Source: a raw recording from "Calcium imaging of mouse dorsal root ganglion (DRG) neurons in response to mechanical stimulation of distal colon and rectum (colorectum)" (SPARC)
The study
The authors keep mouse colorectum, spinal nerves and DRGs (T12 to S1) connected in warm Krebs solution, apply mechanical and chemical stimuli to the colorectum, and image sensory neurons in the ganglia. The aim is to characterise the chemosensitivity of colorectal afferents and where they lie; distension and mucosal shear are applied before the chemicals.

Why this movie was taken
It is one of many recordings collected to test individual neurons by ganglion and stimulus. It shows the L2 DRG of mouse 20200403 (female, 16 weeks, zymosan group; the record does not explain the group). The file name indicates mucosal shear, fluid flow along the colorectal lining; onset times are not recorded. VGLUT2 sensory neurons express GCaMP6f, brighter when calcium rises. Only a small share of the neurons serve the colon. Top: widefield fluorescence, reduced in size. Bottom: the same field, aligned, showing local rise over baseline relative to surroundings (black none, white 4%), lightly smoothed; it hides field-wide changes, and movement, focus shifts, debris or dust can light it up. 175 frames, one kept in 12 of 2100, 0 to 34.8 s; brief events may be missed. Scale unknown; the record's pixel size and frame rate do not fit this file. Not chosen for its content; may be uneventful.

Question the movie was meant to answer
Do any neurons in this ganglion change their calcium signal during mucosal shear, and if so which and when?

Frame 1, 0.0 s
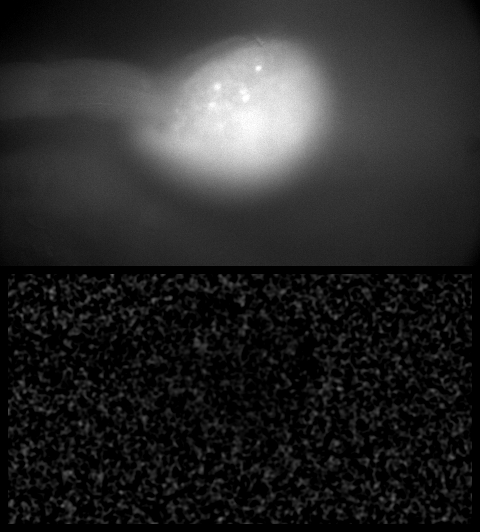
The L2 dorsal root ganglion holds the cell bodies of sensory neurons whose axons split, one branch running out to the periphery and the other into the spinal cord. It appears here as the bright oval swelling, joined to a dimmer nerve or root. Most of its neurons serve skin, muscle and other targets. In mice, the few that supply the colon at this level generally travel in the splanchnic pathway. When fluid shears the mucosa, mechanically gated channels in sensitive endings should depolarise them and fire spikes. Spikes that reach the soma open voltage-gated calcium channels, and GCaMP6f brightens as calcium enters. The recording therefore asks whether shear in the distant gut recruits any of these cell bodies.

At this moment the ganglion shows no clear local calcium response. About half a dozen neuron-sized spots stand out from the diffuse glow of out-of-focus VGLUT2 neurons. Their steady brightness could mean high resting calcium, strong GCaMP6f expression or poor cell health, so it does not by itself show firing. The map of local rises is mostly noise, with only a faint patch near the nerve-side group of bright cells, too weak to call activity. Whether shear has begun is unknown.

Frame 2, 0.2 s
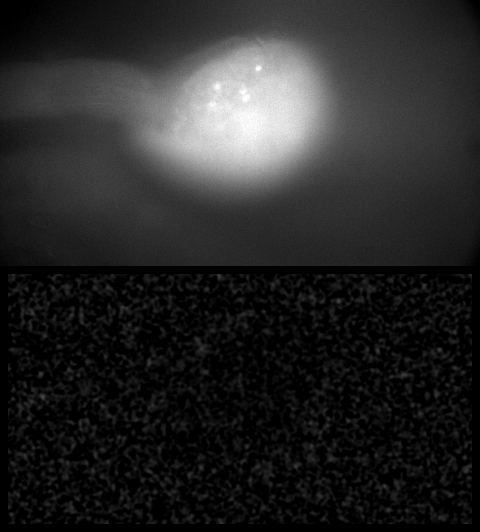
The ganglion's neurons stay at their resting calcium level over this fifth of a second, and none shows a response. The same half-dozen bright cell bodies keep their brightness. The faint patch beside the nerve-side group is still there but no stronger, so it does not behave like a neuron beginning to fire. A small baseline offset or a slight misalignment at the edge of the neighbouring bright cell would explain it as well.

In other neurons GCaMP6f brightens within roughly a tenth of a second of spiking and fades over several tenths, so a strong burst in an in-focus soma should have begun to show by now. One or two spikes, or firing in deeper, blurred cells, could still go undetected. The silence therefore cannot separate shear that has not started from shear that fails to recruit these cells.

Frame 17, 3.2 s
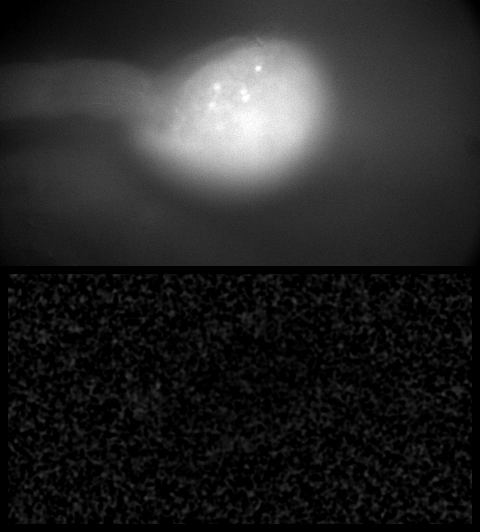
The ganglion's sensory neurons stay quiet for these three seconds, with no cell body showing a calcium rise that stands out from noise. The half-dozen bright somata hold their brightness, so whatever makes them bright is steady on this timescale. The faint patch beside the nerve-side group has sunk back into the noise without ever building up, which weakens the case that it was a responding neuron.

By 2.8 s a very weak, diffuse haze appears at the ganglion's margin below where the nerve joins, and it is still there at 3.2 s. It is broader than a soma and lies where tissue brightness falls off steeply, so a slight tissue shift or focus change is the likeliest cause. A deep, blurred neuron remains possible, but would have to brighten further to be convincing.

Sustained firing should have let calcium accumulate in an in-focus soma by now. Either shear has not begun, or it is not strongly driving the neurons visible here.

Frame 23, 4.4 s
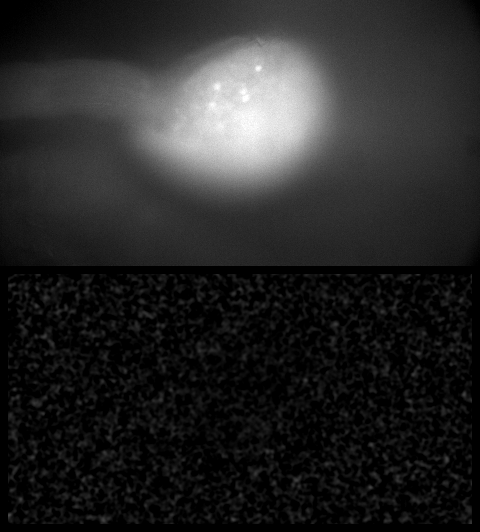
The ganglion's sensory neurons remain at rest, and no cell body shows a calcium rise over these 1.2 s. The half-dozen bright somata keep their brightness.

The weak haze at the margin below the nerve is still just visible at 3.4 s, then is lost in the noise from about 3.6 s onward. It never sharpened into a soma-sized spot or grew stronger. The ganglion's blurred lower edge also looks slightly different by 4.4 s, which fits a small tissue or focus shift better than a neuron firing. A brief, weak response in a deep cell would also fade like this, so it is not strictly excluded.

The continued silence says little about colonic afferents in general. Few neurons at this level supply the colon, any that do may lie out of focus, and shear may not yet have begun.

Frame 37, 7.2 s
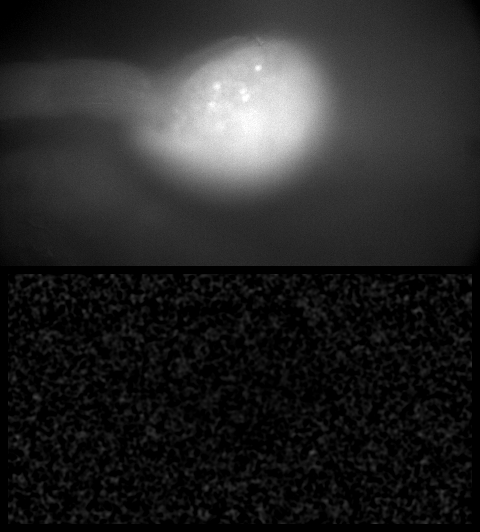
The ganglion's sensory neurons remain near resting calcium through 7.2 s, and none gives a convincing response. The half-dozen bright somata show no clear change in brightness, so there is still no sign that shear has driven them to fire.

The nearest thing to a signal is a very faint spot at 5.4 s beside the bright cell on the nerve side. It is weaker at 5.8 s and lost in the noise by 6.2 s, with no matching brightening in the fluorescence. It lies in about the same area as the opening patch. A dim neuron firing one or a few spikes could flicker like this, because GCaMP6f fades within about a second. Tiny shifts at the edge of a bright soma would also make one place light up repeatedly, and that is probably the better explanation. A stronger, soma-shaped rise, ideally recurring, would be needed to call it activity.

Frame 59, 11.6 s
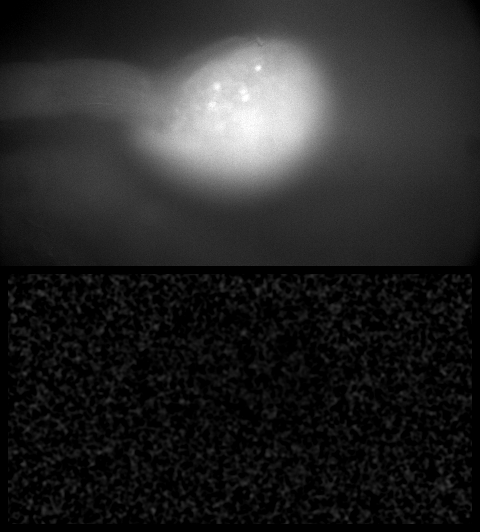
The ganglion's sensory neurons stay at resting calcium from 7.2 to 11.6 s, and none produces a soma-shaped rise. The half-dozen bright somata keep their brightness, and the faint spot beside the nerve-side bright cell does not return clearly, so there is still no good support for a neuron firing there.

A very weak, diffuse haze shows from about 8.0 to 8.6 s near the margin where the nerve joins, and it flickers again between 9.2 and 9.8 s and near 11.0 s. It is barely above noise and lies where the earlier haze appeared, so small repeated movements of tissue at that steep edge probably explain it better than a neuron firing.

If shear is already under way, it is not driving sustained firing strong enough to load an in-focus soma with calcium. Isolated spikes could rise and fade between the sampled frames, and colonic neurons may lie too deep to resolve.

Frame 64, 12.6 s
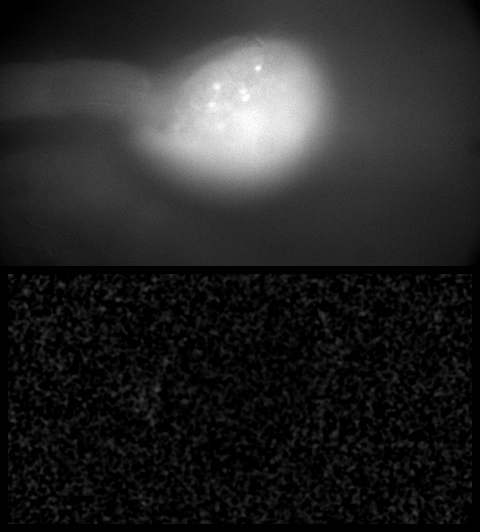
The ganglion's sensory neurons still show no convincing calcium response. The half-dozen bright somata hold their brightness, and no new cell body emerges from the background.

The only change is at the margin. From 12.4 s a weak, diffuse haze appears where the nerve joins the ganglion, and it is slightly clearer at 12.6 s. An even fainter streak may show along the opposite edge at 12.6 s. The haze is broader and more ragged than a soma, and it lies where tissue brightness falls off steeply, roughly where the earlier hazes came and went. Marks along the edge rather than over cell bodies are what a small tissue or focus shift would give, so motion is the likelier cause. If fluid flow in the gut were tugging on the attached nerve, it could move the ganglion this way, but that is a guess. A deep, blurred neuron starting to fire remains possible and would need to sharpen or strengthen.

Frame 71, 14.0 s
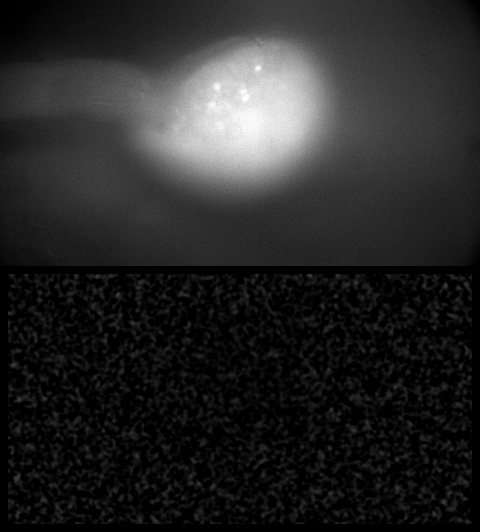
The ganglion's sensory neurons remain at resting calcium through 14.0 s, and the half-dozen bright somata hold their brightness. The haze where the nerve joins is weaker at 12.8 s and lost in the noise from 13.0 s, without ever sharpening into a cell body. The faint streak along the opposite edge has gone too, which favours a brief tissue or focus shift over a neuron firing. So weak a signal from a deep cell would also vanish quickly, so its fast fade alone does not decide the matter.

Weak haze has now come and gone near this margin around 3 s, in flickers between 8 and 11 s, and near 12.5 s. Repeated small movements, perhaps from slow gut contractions or pulses in the bath flow pulling on the attached nerve, could produce this, but so few near-noise episodes cannot establish a rhythm. Nothing yet shows shear recruiting a visible neuron.

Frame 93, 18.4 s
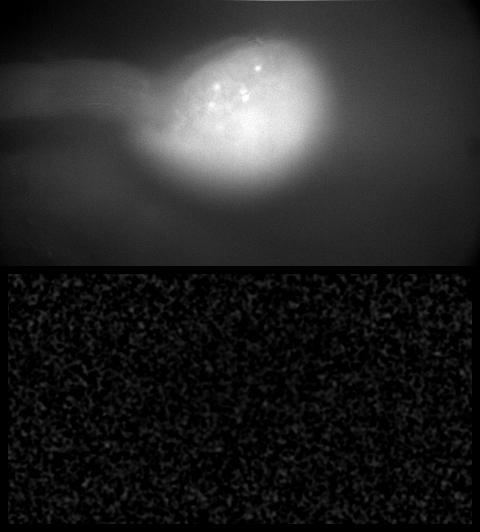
The ganglion's sensory neurons stay at resting calcium from 14.0 to 18.4 s, and no cell body shows a rise that stands out from noise. The half-dozen bright somata keep their brightness, and the area beside the nerve-side bright cell, which gave faint spots earlier, stays silent.

The margin where the nerve joins gives another brief, weak haze from about 14.4 to 15.0 s, with a small spot at its ganglion-side end at 14.6 s, and then stays quiet to 18.4 s. The spot lies at the rim of a small dark pocket in the ganglion's surface, where a slight shift of tissue would change brightness without any calcium entering a cell. The episodes so far are unevenly spaced, which does not fit a steady pull from gut contractions or bath flow, although short ones could be missed.

More than half the recording has now passed without a convincing response. If shear is under way, the visible neurons are either not colonic, insensitive to it, or firing too sparsely to detect; if it has not begun, this is simply baseline.

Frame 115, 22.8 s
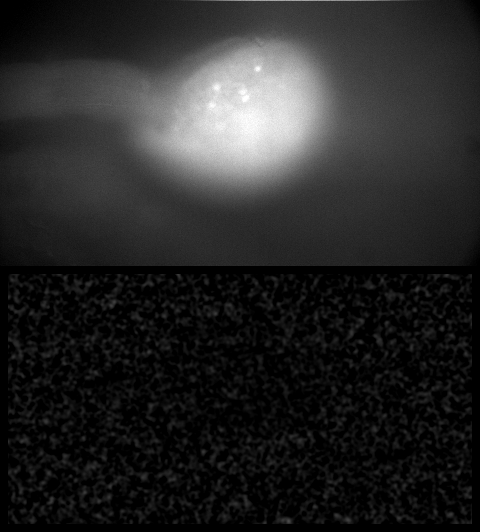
The ganglion's sensory neurons stay at resting calcium from 18.4 to 22.8 s, and none produces a soma-shaped rise. The half-dozen bright somata hold their brightness, and the area beside the nerve-side cell stays at noise. The margin where the nerve joins gives one more weak, diffuse haze from 18.6 to 19.0 s, then is quiet. As that haze appears, the nerve-side rim of the small dark pocket brightens slightly while the opposite rim dims, which is what a small displacement of tissue would do and what calcium entry alone would not.

The quiet is most informative for neurons near the focal plane, because the map's noise is lowest over the bright ganglion. There a soma-sized rise of about 3% over the local brightness should usually stand out, whereas one of 1% would not. Deeper neurons are harder to exclude: the glow of the many silent cells around them would dilute their calcium rise to a small fraction of the local signal. Sparse colonic firing could therefore be hidden, but nothing here shows shear recruiting a neuron.

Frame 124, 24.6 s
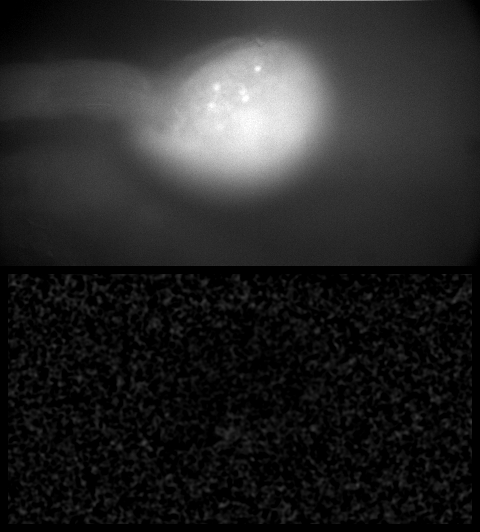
One deep neuron may be starting to gain calcium near the ganglion's lower flank, while the in-focus cells stay at rest. A soft patch appears there at about 24.2 s and holds through 24.6 s, about 0.4% brighter than the tissue on either side of it along the same flank. It is blurred, as a cell below the focal plane would be, and it stays over one place. Edge movement should have brightened the neighbouring flank too, so firing in a deep cell has to be taken seriously, though the signal is small and only a few frames old. The half-dozen bright somata show no distinct brightening.

A separate weak haze returns where the nerve joins at 24.0 to 24.2 s and has largely faded by 24.4 s. Here the two rims of the small dark pocket change in opposite directions, so this part is probably a small tissue movement. The patch begins with that movement, so a shared cause is not excluded; a signal that outlasts the movement and fades slowly would favour calcium.

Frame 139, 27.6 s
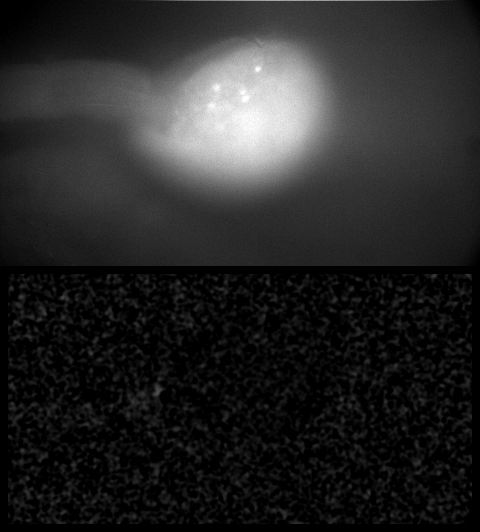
A deep sensory neuron probably gains calcium briefly near the lower flank. The soft patch reaches its peak at about 25.0 to 25.2 s, roughly half a percent above the flank beside it, weakens at 25.4 s and is lost by about 25.8 s. It outlasts the movement where the nerve joins by about a second and fades gradually, as GCaMP6f would after a short burst. In three other recordings of this ganglion, one of shear and two probably of distension, a rounder, stronger glow rises and falls at the same site, which makes a real cell likelier. A local focus change is not excluded. Nothing here ties the rise to shear: in one of those recordings the cell was already bright at the first frame, so it may fire on its own.

At 27.6 s haze returns where the nerve joins, with a compact spot at its ganglion-side end, but this looks like movement. The spot is the nerve-side rim of the small dark pocket: it brightens by about 2% while the opposite rim darkens by about as much, just as the whole ganglion makes a small step in position. The deep cell's site does not brighten during this larger movement, which further separates that patch from motion. The half-dozen bright somata show no distinct calcium rise.

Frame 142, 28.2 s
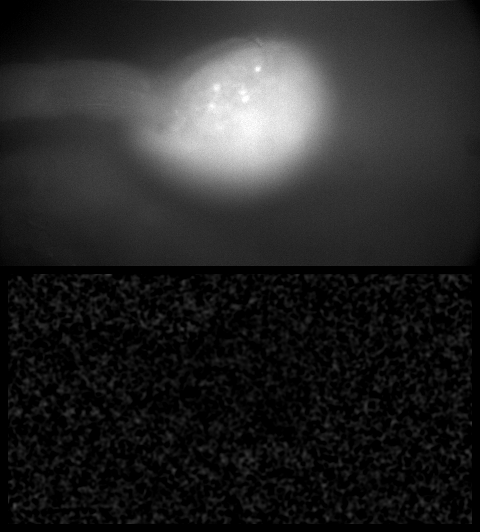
The ganglion's sensory neurons stay near resting calcium, and the spot where the nerve joins is best explained by tissue movement rather than a neuron firing. It weakens in the same place at 27.8 s and is lost in the noise by 28.0 s, along with the haze around it. That fade alone does not decide the matter, since GCaMP6f in a weakly firing neuron could dim below noise this fast. More telling is that the dark area beside the spot goes with it. Calcium entering one soma would not by itself darken its neighbour, whereas a small displacement of the dark pocket produces both and undoes both when it slips back.

The ganglion as a whole stays in its new, slightly shifted position through 28.2 s, so only the tissue where the nerve joins has relaxed. The nerve fibres and bright somata stay about as sharp as before, which points to sideways movement more than a change of focus, and no cell body shows a calcium rise with it.

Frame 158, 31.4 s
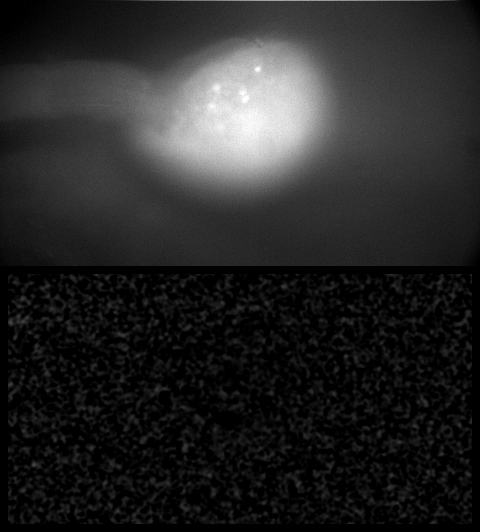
The ganglion's sensory neurons stay at or near resting calcium from 28.2 to 31.4 s, and none produces a convincing rise. The half-dozen bright somata keep their brightness, and the map over them stays near its noise floor.

The haze where the nerve joins does not return; at most a very faint spot shows at the rim of the dark pocket at 31.4 s, again with slight dimming on the opposite rim. A neuron firing repeatedly there should have brightened again or held some calcium between bursts, so this adds modest support for the movement reading. At the deep cell's site on the lower flank, the fluorescence may lift by about 0.3% for less than a second near 30 s, but the map does not show it, so a second burst cannot be claimed.

The ganglion keeps drifting slowly from its position after the 27.6 s step. If that step was a pull on the nerve, which is a guess, it was not followed by any clear firing in the visible cell bodies. Sparse firing and deep colonic cells remain the main gaps.

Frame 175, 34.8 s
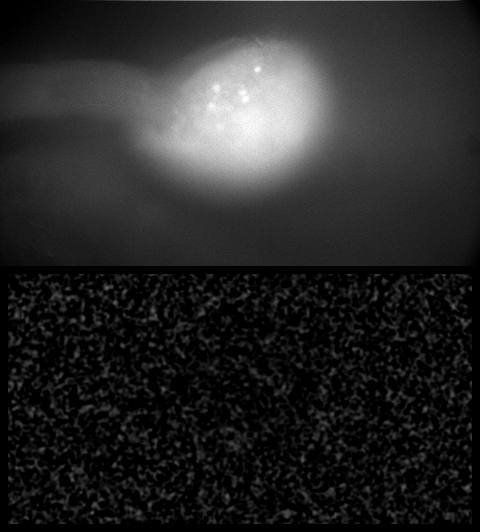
The ganglion's in-focus sensory neurons end the recording at resting calcium, with no soma-shaped rise between 31.4 and 34.8 s; the half-dozen bright somata stay within about 1% of their surroundings. At 33.8 s a small elongated spot shows where the nerve joins, now on the ganglion side of the dark pocket with darkening on its nerve side, the reverse of 27.6 s. A neuron cannot swap sides like this, so the pocket has probably slipped the other way. At 34.8 s the map's speckle grows stronger everywhere, including over empty bath. Calcium entry could not do that, so it is probably extra noise from having fewer frames to average at the end of the file, and a faint patch at the lower margin then cannot be trusted.

Across the sampled 35 s, no in-focus neuron shows recruitment by shear. The one probable neural signal is the weak rise in a deep cell on the lower flank at 24.2 to 25.4 s, and nothing shows that shear caused it. Silence is unsurprising here: mucosal afferents make up only about 4% of mechanosensitive splanchnic afferents in mice, and muscular-mucosal ones are confined to the pelvic path [PMC6288476]. Sparse spikes, deep cells and an unrecorded onset leave other explanations open, so this is not proof that L2 lacks shear-sensitive afferents.

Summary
The L2 ganglion holds sensory cell bodies whose axons link peripheral targets to the spinal cord. If mucosal shear excites a colonic ending, spikes reaching the soma should let calcium in and brighten GCaMP6f. No in-focus neuron did this between 0 and 34.8 s: the half-dozen bright somata stayed within about 1% of their surroundings.

One deep neuron probably did show a weak rise. A soft patch on the lower flank appeared at 24.2 s, peaked near 25.0 to 25.2 s at about half a percent above the flank beside it, and was gone by about 25.8 s.

The other local signals fit movement. Weak haze came and went where the nerve joins, near 3, 8 to 11, 12.5, 14.6, 18.8, 24.2 and 27.6 s. The compact spot at 27.6 s, the strongest signal, is one rim of a small dark pocket; it brightened as the opposite rim darkened and the ganglion stepped in position. At 33.8 s the bright and dark sides were reversed. The faint spots beside the nerve-side bright cell, at the start and near 5.4 s, are probably movement too; the second came as the ganglion shifted.

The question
The movie answers this only partly. No in-focus neuron changed its calcium detectably. Rises of about 3% in a soma-sized area should usually have been seen; rises of 1% would not. The deep cell at 24.2 to 25.4 s is the only neural candidate. It stayed over one place, outlasted the movement at 24.2 s, and did not light up during the larger movement at 27.6 s. The same site glows more strongly in three other recordings of this ganglion, one of shear and two probably of distension.

Whether shear caused it is unknown. Its onset is not recorded, and in one of the other recordings the site was already bright at the first frame, so the cell may be active on its own. The rise is also far below the 3% that similar work required for a response [PMC6513768], though glow from silent cells would dilute a deep cell. The movie cannot show that L2 lacks shear-sensitive afferents, but few are expected: in male mice, tracing from the distal colon found cells mainly at L6, with far fewer at T13 to L1 [PMC11263295], and mucosal afferents are rare in the splanchnic path [PMC6288476].

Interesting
1. A deep cell on the lower flank waxes and wanes across four recordings of this ganglion. Ongoing activity, perhaps raised by zymosan if this mouse was treated that way, is a guess. Refocusing on that cell, with a long recording before any stimulus and control mice, would test it; labelling from the colon would show whether it is colonic.

2. The tissue where the nerve joins moves repeatedly relative to the ganglion, at uneven intervals. I am confident of movement at 27.6 s, but its source, such as gut contraction or bath flow, is a guess. Tracking ganglion position alongside gut video, with and without flow or a smooth-muscle blocker, would test it.

3. A few somata stay much brighter than their neighbours. This could mean strong GCaMP6f expression, high resting calcium, poor health, or a place nearer the focal plane. A calcium-insensitive reference signal, a viability dye and a final depolarisation with high potassium would separate these.

